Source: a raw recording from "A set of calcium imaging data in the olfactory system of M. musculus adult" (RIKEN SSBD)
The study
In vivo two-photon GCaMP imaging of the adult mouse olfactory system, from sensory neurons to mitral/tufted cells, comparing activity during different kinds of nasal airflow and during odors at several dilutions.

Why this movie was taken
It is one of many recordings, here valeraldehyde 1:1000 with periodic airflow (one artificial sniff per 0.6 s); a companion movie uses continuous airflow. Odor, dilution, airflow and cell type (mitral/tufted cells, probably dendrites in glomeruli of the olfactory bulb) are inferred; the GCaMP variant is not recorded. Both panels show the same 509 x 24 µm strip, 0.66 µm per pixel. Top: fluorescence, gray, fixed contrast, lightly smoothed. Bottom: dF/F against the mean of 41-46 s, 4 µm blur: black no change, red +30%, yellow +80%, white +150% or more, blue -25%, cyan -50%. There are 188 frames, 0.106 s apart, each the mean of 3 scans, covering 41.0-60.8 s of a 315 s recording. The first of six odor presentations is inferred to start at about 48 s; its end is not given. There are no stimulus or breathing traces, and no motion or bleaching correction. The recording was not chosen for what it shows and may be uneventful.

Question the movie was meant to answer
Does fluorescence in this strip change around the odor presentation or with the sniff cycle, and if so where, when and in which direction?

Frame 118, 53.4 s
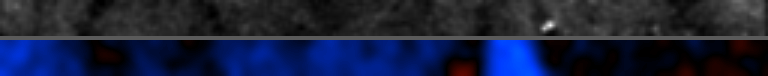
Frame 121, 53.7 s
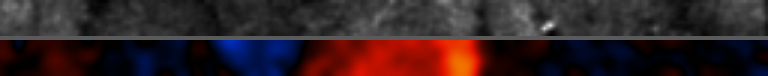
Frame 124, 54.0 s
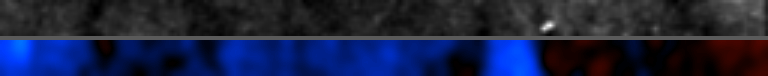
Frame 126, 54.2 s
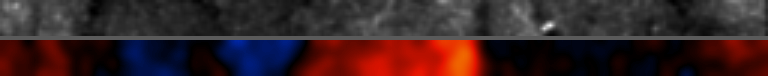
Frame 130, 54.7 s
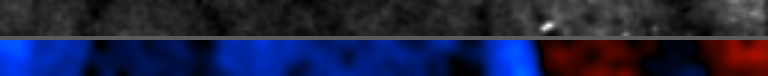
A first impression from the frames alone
Two forms of post-odor suppression: lost peaks in the bright patch, a lowered level in the neighbour. Seen, with values from the notes: the bright patch keeps troughs near 24-25% below baseline while its peaks climb from 17% below (51.3 s) through baseline (53.7 s) to about 13% above (54.9 s). Its swing therefore grows several-fold over a nearly fixed floor. The neighbour instead keeps a modest swing with both crest and trough lowered (about 5% to 14% below near 55 s). Inference: the patch looks like reduced gain of phasic drive, perhaps presynaptic inhibition or receptor adaptation. The neighbour looks like a subtractive shift, perhaps tonic inhibition or less tonic input. The notes called both a lowered level. A fluorescence floor in the patch could mimic the gain change.

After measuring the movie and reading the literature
After-odor dimming: two different forms not supported
After one odor pulse in one mouse, two spots in the olfactory bulb dimmed for seconds and looked differently affected, but in both the sniff rhythm and the overall brightness shrank together, each by its own amount, although a third nearby spot did not follow that simple rule.

Limits first: this is one odor presentation, and the test on which the claim depends most, repetition across presentations, cannot be run. Three glomeruli were suppressed after the odor; two of three follow the rule below and the centre does not.

A short odor response at about 49-50.5 s was followed by seconds of dimming. The reader saw lost peaks over a fixed floor in the bright patch, and an intact swing on a lowered level in the neighbour. The quoted numbers are correct. The patch trough, however, was -19% before odor, -30% just after, flat near -25% for about two seconds, then back to about -21%. The neighbour's sniff swing also fell, to 0.54 [0.42-0.71] of its earlier size, then 0.66 and 0.78.

Fitting the pre-odor sniff waveform with free level and gain, both sites are consistent with scaling above a near-dark floor: 13.4 for the patch, 3.9 for the neighbour, a shared 7.6 allowed under conservative errors (dchi2 2.0) and strained under raw ones (4.6). Patch gain about its own trough is excluded in all window choices. Pure subtraction in the neighbour is disfavoured (chi2 22 on 8 windows), but only weakly (12 on 7) with shifted windows. Planted two-form signals give results unlike those measured. The factors differ: above-floor light first fell to 0.50 in the patch and 0.20 in the neighbour. So the sites share at most a form, not a depth or a time course.

Against my reading: the centre lost swing (0.51-0.55) much more than level (0.75-0.95); the neighbour's early swing is partly spill-over or phase-shifted by 72 ms; two late patch windows keep level but not swing; and the far-left glomerulus, not suppressed, also declines slightly.

Could processing produce it? Averaging three scans lowers all swings equally before and after odor, the 4-µm blur can mix adjacent sites, about 5.65 samples per cycle blur single peaks, and the unknown offset moves the floor, though not the measured changes in swing and level. Gray decoding was verified against the dF/F panel (r about 1.000). Only 20 s of 315 s was available. None of these explains the level drop, seen also under continuous airflow in 1 of 1 other movie.

Seen: joint loss of swing and level in two sites. Untested: cause, including sensory drive, presynaptic inhibition, adaptation or indicator compression. Post-odor suppression itself is known (PMC13066794). The probable source paper could not be read. Verdict: real suppression; the two-form interpretation is not supported.

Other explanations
1. Two forms, as the reader said (patch gain over its fixed trough, neighbour pure subtraction). Patch half rejected in every fit; neighbour half rejected in most, weakly in one. About 8%.

2. Mixed: swing and level change by different amounts. For: the centre glomerulus (1 of 3); neighbour first window level 0.20 against swing 0.37±0.22; adding the patch or mid trace as spill-over takes a significant share of the neighbour's early swing (0.20±0.02, 0.13±0.02) and leaves own gain 0.23-0.36; its early swing is shifted 72 ms. Patch at 57.3 and 59.7 s: level 0.94 and 0.93 against gain 0.77±0.10 and 0.78±0.09. Against: scaling fits patch and neighbour within error. About 25%.

3. Indicator compression near its floor mimics scaling. Patch troughs (25-30) stay above dark gaps (10-13) and rise with recovery, but compression is untested. It could underlie any of the above.

4. Motion, focus, bleaching. Shifts are negligible, hot-spot swing rises to 1.96, and the drop repeats in the other movie. Under 3%.

5. Weaker sniff airflow. Mid and hot glomeruli swing more in the same seconds. Under 2%. A mild general decline (far-left 0.76-0.99) remains possible.

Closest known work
Nearest: PMC13066794 (opened by keyword). Mouse mitral/tufted glomerular dendrites; odor-responding glomeruli are suppressed after odor, lasting long after offset. Same: suppression of responding glomeruli after odor. Differs: awake mice, 5-s odors, population vectors; the passages read do not split sniff swing from level. Left as new: only that split, in two sites and one presentation.

PMC8059884 (opened by keyword): suppressive calcium responses nearly always accompanied by glutamate suppression, which makes reduced input plausible. Its Results also report suppression in 17% of significant calcium responses against 7% of glutamate responses under anesthesia, so some may be postsynaptic. No gain/offset test.

PMC4585128 (opened by keyword): habituation after a 30-s odor, attributed to sensory-neuron adaptation; minutes-long, measured on odor responses.

PMC7378796 (opened by keyword): sniff-locking background.

PMC5719977 (abstract only): mitral cells adapt to continuous odor.

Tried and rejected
Fixed patch trough. Pure subtraction in the neighbour: rejected except in one conservative window choice. A rule for every glomerulus: rejected, the centre fails it and the hot spot prefers floor 11.1 [9.0,12.8] over 7.6. Common depth in both sites: rejected, the early fraction left is 0.50 against 0.20. Absolute offset: only offset plus display limit is recoverable, about 53 gray units in the main movie. Spill from the hot glomerulus into the patch: too collinear to decide. Sub-regions: 4 of 4 patch and 6 of 6 neighbour pieces fit floor 7.6 (chi2 at most 8.5) and prefer it to their trough; 5 of 6 neighbour pieces give gain-1 chi2 above 17 and one gives 11.4. These pieces are not independent.

